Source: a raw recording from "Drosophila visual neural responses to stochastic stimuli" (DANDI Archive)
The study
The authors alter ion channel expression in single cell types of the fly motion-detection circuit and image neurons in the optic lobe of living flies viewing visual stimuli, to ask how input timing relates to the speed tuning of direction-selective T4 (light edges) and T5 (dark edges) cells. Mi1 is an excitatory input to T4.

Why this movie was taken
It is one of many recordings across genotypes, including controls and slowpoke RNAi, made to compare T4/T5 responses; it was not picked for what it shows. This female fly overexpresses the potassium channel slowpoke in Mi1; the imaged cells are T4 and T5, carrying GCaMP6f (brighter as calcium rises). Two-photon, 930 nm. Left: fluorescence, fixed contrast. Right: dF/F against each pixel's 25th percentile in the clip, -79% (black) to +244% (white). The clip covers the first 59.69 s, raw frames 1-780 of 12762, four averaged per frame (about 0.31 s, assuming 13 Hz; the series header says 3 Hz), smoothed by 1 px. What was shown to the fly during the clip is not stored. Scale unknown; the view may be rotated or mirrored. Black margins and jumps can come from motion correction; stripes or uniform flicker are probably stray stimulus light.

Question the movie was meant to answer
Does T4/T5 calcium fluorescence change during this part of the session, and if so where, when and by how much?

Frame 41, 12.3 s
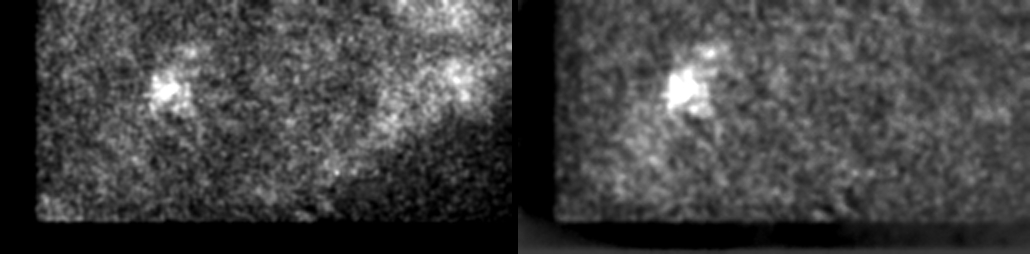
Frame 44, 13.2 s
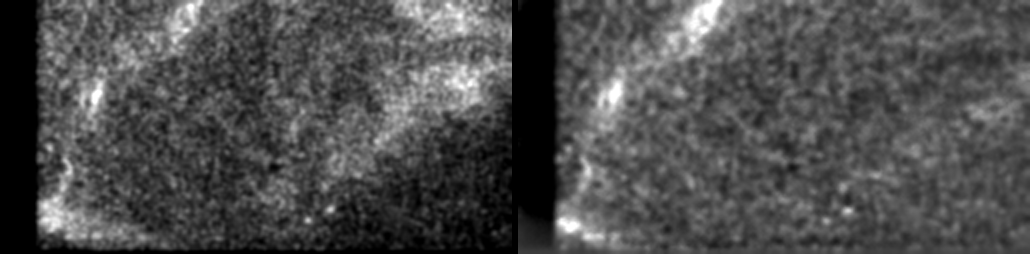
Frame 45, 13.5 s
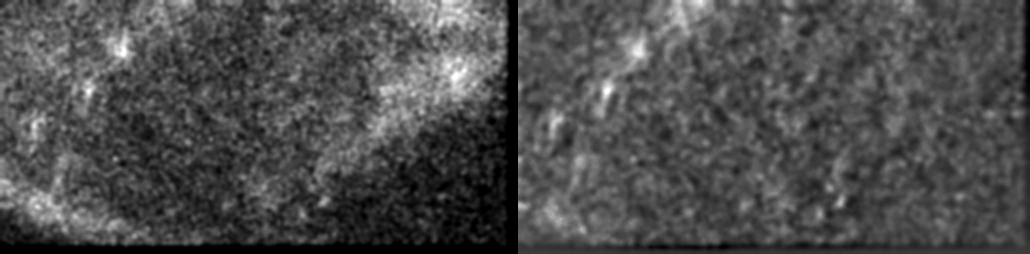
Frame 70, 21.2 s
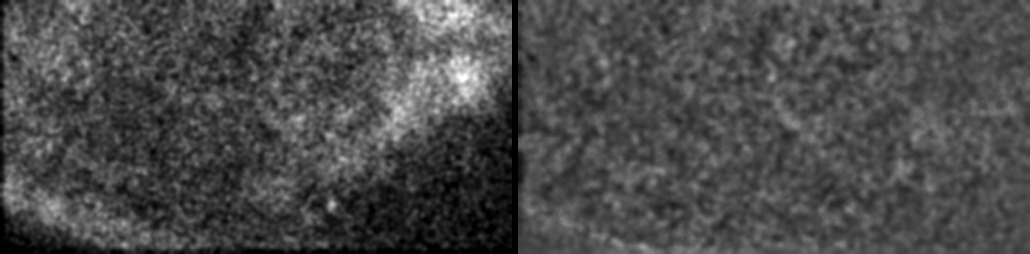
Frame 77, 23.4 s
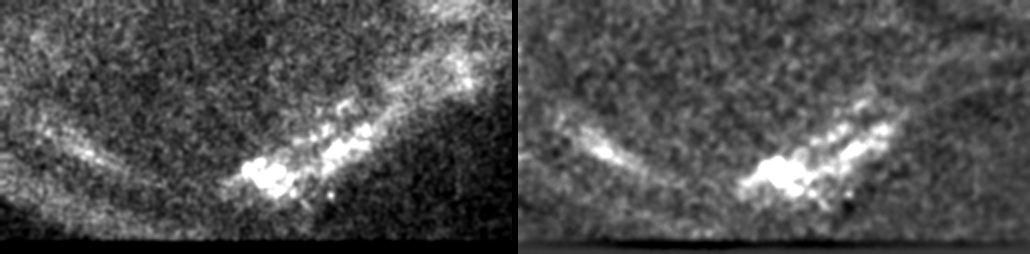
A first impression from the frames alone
Five passages through the lower oblique band are 12.0 s apart whatever the direction; sites farther along shift early or late symmetrically. In my notes and the sheets, the lower oblique band lights at 11.4, 23.4, 35.4 (faintly), 47.4 and 59.4 s, so every interval is 12.0 s. The inner-side focus lights at 11.7, 23.7, 35.1, 47.1 and 59.7 s (intervals 12.0, 11.4, 12.0, 12.6 s). The far-border arc comes 1.8 s after the band passage in sweep 1 and about 1.9 s before it in sweep 3. This is the pattern expected if an edge crosses on a fixed 12 s cycle along one path and reverses every second crossing. A site with equal intervals in both directions represents the middle of that path. The plane would then cover only about half of the path: in sweeps 1, 2 and 5 the edge would already be moving for seconds before these cells answer. Stray light climbing by about 57 s in other flies, before the 59.4 s onset, agrees. If the screen was centred on the fly and the motion was horizontal (both guesses), the lower oblique band maps near the frontal midline, sweeps 1, 2 and 5 are front-to-back, and 3 and 4 are back-to-front.

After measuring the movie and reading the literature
Evenly timed waves reveal a reversing visual stimulus
In this fly, waves of nerve-cell activity repeat on a 12-second clock and reverse direction after every two passes, as expected if alternating light and dark edges swept back and forth across the screen; two other flies show it clearly and two more in part.

T4 and T5 cells answer as an edge crosses their small patch of visual space. Because the optic lobe keeps the layout of the eye, an edge crossing a screen should send a front of calcium through the tissue. This movie shows five such fronts in a minute.

What could not be tested comes first. The stimulus record and the paper were not available, nor the raw frame rate, and stray light in this fly is too noisy to time edge onset.

The reader's timing holds. The lower band peaks at 11.38, 23.38, 35.08, 47.08 and 59.38 s, with 4 of 4 intervals within one frame of 12 s. With one clock and one position per site, the sequence forward, forward, back, back, forward ranks first of 16, and 172 of 179 blocks fit to within a frame. Sites late going forward are early by the same amount coming back. The last sweep's direction is least secure, since the clip ends.

Averaging four raw frames limits timing to about 0.3 s but cannot create a reversing order. Motion correction is the larger worry: all sweep-5 peaks and most sweep-4 peaks lie in shifted frames. Without shifted frames, 41 blocks still favour the same order, with a looser fit (0.31 against 0.15 s). Sweep 2 has no large jump.

Of five other movies, two repeat the pattern clearly (170 of 180 and 115 of 144 blocks). One has only 13 usable blocks. One fails over the whole frame and fits only in its upper field, a region chosen after seeing the map. The fifth has no clear cell response but its stray light ramps up, down, up, down and up on the same clock. So light and dark edges alternate, which the reader missed. In that fly the light reaches 10% at 8.9 and 56.6 s, two to three seconds before the first responses here at 11.08 and 59.38 s; the comparison assumes both flies had one schedule.

The timing and reversal are seen; a sweeping edge as the cause is inferred, strongly. In 819 of 854 blocks the position is on one side of the zero point, so the plane probably covers half the path, provided forward and back sweeps mirror each other. The frontal midline, horizontal motion and front-to-back direction are untested.

Light-edge T4, dark-edge T5 and edge-based selection of regions are established. What remains is a reconstruction of this file's unrecorded stimulus. It says nothing about Mi1-slowpoke. Interest is low, though useful for reanalysis.

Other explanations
1. Spontaneous or self-propagating waves (<1%). Against: the clock matches stray screen light in another fly; 0 blocks in 5 of 5 windows between sweeps.
2. Motion correction or brain movement making the fronts (about 3% for the whole effect; it may well distort positions in sweeps 3-5). For: jumps coincide with most sweep-4 and all sweep-5 peaks, and the fit loosens without them. Against: sweep 2 has no large jump and a clear front; signs keep first rank without jump frames (41 blocks); rec_15982953's record lists no shifts over 8 px and 170 of 180 blocks fit.
3. Stray light mistaken for calcium (<1%). Against: it is broad and lasts a whole phase; responses are local, brief and travel; rec_15982390 has stray light but 0 blocks at z>8.
4. No reversal: all-plus signs give rms 0.585 against 0.126 s.
5. Light/dark latency difference making the shifts (<2%). In the main fly the fitted lag is -0.014 s (-0.049 to 0.020). It is not zero everywhere: -0.17 s (-0.25 to -0.11) in rec_15982953, still far below the 1-2 s shifts.
6. Unequal forward and back paths, so s=0 is off-centre (about 20-25%). Not excluded. Stray light in rec_15982390 puts its own reversal offset at 0.4 s, not 0, which uneven light pick-up or an offset centre could both give.

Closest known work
PMC13211874 (opened), nearest: T4/T5 regions extracted from responses to light and dark edges moving in four directions. Same: the kind of stimulus inferred here. Differs: other lab, manipulation and an 80-degree screen; the passages read give no passage-time map.
PMC7069908 (opened): review; T4 answers moving light edges, T5 dark edges; T4 dendrites in medulla layer 10, T5 in lobula, terminals in four lobula-plate layers. Same: polarity-specific responses in separate places. Differs: no clocked forward/back timing.
PMC5047565 (opened): T4/T5 terminals imaged, lobula plate called a topographic map. Differs: gratings, not sweeping edges.
PMC6823504 (opened): Mi1 imaging at about 13 Hz with a panoramic screen; bleed-through subtracted in line scans. Differs: full-field flicker.
PMC5737883 (opened): T4/T5 reverse-phi; background only.
Left as new: only the reconstruction of this file's unrecorded edge order and cycle. Using opposite sweep directions to cancel response delay is a standard mapping method (established knowledge; a check found human mapping papers, none opened).

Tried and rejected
- Separate stray-light ramp fits in the main movie: too noisy.
- Joint stray-light fit for reversal offset: only rec_15982390 informative (s=0.4); best values elsewhere are -0.0, -0.2, +0.4, -0.4 and -0.6 s, mixed in sign.
- First iterative fit's bootstrap limits were implausibly wide, probably poor convergence; replaced by direct least squares.
- rec_15982770 whole-frame fit failed; the rows<20 subset was chosen after seeing the map, so it is weak support.
- Light-minus-dark latency: below one frame, inconsistent between flies, no claim about slowpoke.
- Amplitude maps: sweeps 2-4 correlate (0.66) but 1-3 do not (0.05), so they do not cleanly separate light from dark sweeps.
- Left arc: s about 1.6 s in light sweeps and 0.2 s in dark ones, so one place can hold two structures and one s per block fails there.
- Edge speed in degrees: no screen geometry.

